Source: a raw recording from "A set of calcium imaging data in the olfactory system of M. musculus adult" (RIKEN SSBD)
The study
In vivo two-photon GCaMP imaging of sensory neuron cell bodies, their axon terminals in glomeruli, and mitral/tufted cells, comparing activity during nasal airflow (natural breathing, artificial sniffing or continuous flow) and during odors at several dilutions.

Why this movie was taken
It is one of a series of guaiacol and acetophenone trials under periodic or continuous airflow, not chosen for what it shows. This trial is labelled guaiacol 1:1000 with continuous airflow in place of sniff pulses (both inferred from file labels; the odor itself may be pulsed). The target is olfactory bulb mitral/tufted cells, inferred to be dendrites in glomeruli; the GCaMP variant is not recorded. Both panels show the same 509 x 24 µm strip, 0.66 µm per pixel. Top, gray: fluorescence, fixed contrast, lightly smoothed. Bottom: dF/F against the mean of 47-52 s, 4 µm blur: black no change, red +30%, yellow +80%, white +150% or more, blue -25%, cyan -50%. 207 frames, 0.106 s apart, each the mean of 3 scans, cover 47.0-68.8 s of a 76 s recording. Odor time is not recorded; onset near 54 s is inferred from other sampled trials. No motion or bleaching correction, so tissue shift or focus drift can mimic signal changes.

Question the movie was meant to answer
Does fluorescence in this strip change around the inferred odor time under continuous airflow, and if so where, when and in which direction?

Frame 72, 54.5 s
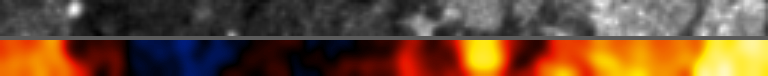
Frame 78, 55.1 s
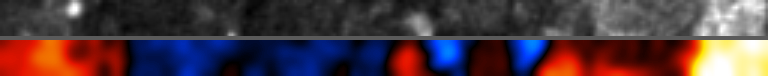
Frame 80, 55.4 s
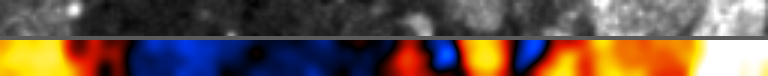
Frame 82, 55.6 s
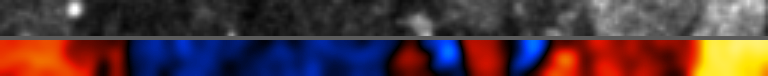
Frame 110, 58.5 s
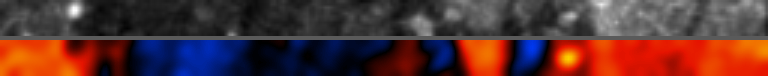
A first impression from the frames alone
A cell-sized spot integrates across bursts and stays raised for 2-3 s after the surrounding glomeruli fall below baseline. Seen: during the bursts a round spot stands out from its surroundings (56.3-60.0 s), most clearly at 58.5 s, where a small bright body also appears in raw fluorescence. It remains clearly raised in the 58.1 s trough, when the bright patch is near baseline. At 60.7 s it is an isolated rise inside tissue that has gone below baseline, and it fades through 61.3-63.2 s. The notes missed it. Inference: it may be the soma of a tufted or other labelled juxtaglomerular cell, where slow calcium clearance or continued firing smooths the bursts. Scattered light from neighbours cannot explain a rise that outlasts theirs.

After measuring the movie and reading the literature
One cell stays lit after the odor stops
In one mouse smelling guaiacol, a cell-sized spot stayed brighter than the tissue right around it for about two to three seconds after the response ended in 3 of 3 guaiacol trials and in 0 of 3 acetophenone trials; the likeliest reason, not tested here, is that calcium clears slowly from that cell body.

What was not tested comes first: no spikes, z-stack, cell marker or second animal is available, so the cause and cell type are inferred.

The spot is real. In raw fluorescence a compact body, 8-10 µm across, sits in the dark gap between the flank of the compact area and the bright patch. During guaiacol bursts its troughs stay at about half of its peaks, against 3-21% for the ring and two nearby patches. When the bursts end the adjacent tissue falls below baseline within a few tenths of a second, while the spot drops part of the way and then fades over 1.3-2.2 s. The same happens in 3 of 3 guaiacol trials. A scan of 91 overlapping sites per movie ranks this spot first in all three. Averaging three scans, light smoothing, gamma, clipping and drift of about 0.3 µm cannot make a tail of this length.

The claim needs narrowing. Measured against its own baseline the rise lasts about 2-3 s in two trials but only about 1.5 s in the third; the longer ring-subtracted duration partly reflects the ring's own dip. Not all tissue is suppressed: a broad region further left is raised after the odor. 'Integrates' overstates a modest climb of the troughs.

With acetophenone the tail is absent in 3 of 3 trials, but the spot was not active late in those trials, so this shows odor-selective activity only. A body 33 µm away is slow with acetophenone in 3 of 3 trials and not with guaiacol. Light scatter, movement or lingering odor cannot easily produce this swap.

The likeliest account is slow clearance in a cell body with neuropil light mixed in. After ring subtraction, the fall between bursts (1.0-1.5 s) comes near the tail (1.6-2.5 s). It remains faster in 3 of 3 trials, which leaves room for continued firing. Two other bright structures show no such tail, so slowness was seen in 2 of 4 examined, not as a rule.

The nearest paper opened, PMC8059884, already reports slower decay in tufted somata than in glomerular neuropil, though slight. PMC4219419 reports slow, varied interneurons and fast tufted cells, which argues against assuming a tufted cell. What is left as new is one clear example and its odor-swapping neighbour. The source paper could not be read. Interest is low to modest; a z-stack with a cell marker and a recording of spikes from this cell would settle the cause.

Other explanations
1. Continued low-rate firing after the odor, alone or with slow clearance: about 20%. For: tail slower than the between-burst fall in 3 of 3 trials; other structures fast. Against: smooth decline, no plateau. Needs spikes; not testable here.
2. Scattered or out-of-focus neuropil light as the cause of the tail: under 2%; the ring is below baseline while the spot is above its own. It probably does feed the fast component.
3. Tissue shift or focus change: about 2%. In-plane drift about 0.5 px (0.3 µm) at most in 102; axial shift not measurable, but a repeat limited to guaiacol makes it unlikely.
4. Lingering odor as the sole cause: about 2%; adjacent neuropil falls at once. Lingering drive to this cell alone cannot be excluded.
5. Noise, smoothing, gamma or averaging artefact: under 1%. Three-scan averaging acts over 0.1 s; no floor clipping in spot or ring and no near-saturated spot pixels; the rise is in raw fluorescence.

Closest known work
Nearest: PMC8059884 (opened, passages). GCaMP6f in CCK tufted cells: inhalation transients near-synchronous in neuropil and somata, with 'slightly slower rise and slower decay in the somata'. Same: soma slower than glomerular neuropil. Differs: described as slight there; here a tail of over 1 s after a burst train, above baseline while adjacent neuropil is below, in one spot of unproven type. It cites persistent mitral discharge (Matsumoto 2009) and an odor afterimage (Patterson 2013); neither opened.
PMC4219419 (opened, passages): tufted decays fast and homogeneous, glomerular interneurons slower and varied; some mitral and interneuron responses rise and decay slowly. Same: slow single cells. Differs: no matched adjacent-neuropil contrast in passages read; its fast tufted cells count against calling this one tufted.
PMC6597857 (opened): sister somata differ in duration after single artificial inhalations. Differs: single inhalations, no post-train tail in passages read.
PMC3578271 (opened, passages): juxtaglomerular ON and OFF cells around glomeruli. Differs: OFF responses are rises at offset, not a decaying ON response.
PMC6974354 (opened, passages): cortical layer 5 somata slower than dendrites. Same principle, other neurons.
PMC3610170 and PMC8127944, opened, passages: nothing matching.
Left as new: only this particular example and its odor-swapping neighbour.

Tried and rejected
Rejected: neuropil light as the tail's cause (ring weights 0.5, 0.8, 1.0); in-plane drift; saturation of the spot; floor clipping; a single slow filter of the bright patch as a full account (R2 0.92 at most); the idea that every bright structure is slow (x=451 and x=422 are not).
Against the reading or limiting it: the unsubtracted rise in 104 lasts only about 1.5 s; the absolute tail map, without ring subtraction, does not single out the spot in 102 (17.7 at spot, up to 19.4 elsewhere); x=358 passes z=5 in 102; in 99 sites at x=710-734 pass as well, but there sniff-locked activity continues after the odor. x=422 falls only over 0.5-1 s to one fifth in acetophenone. The x=519 body clips in 25-31% of samples during the odor, so its peak and half-time are unreliable. Tail constants depend on the fit (101: 2.17 to 2.35 s).
Seen once, not pursued: in 99 the spot rises from about 67 s (5-9 SD), long after acetophenone.
Not possible here: cell identity (z-stack), spikes, true stimulus times, other animals.

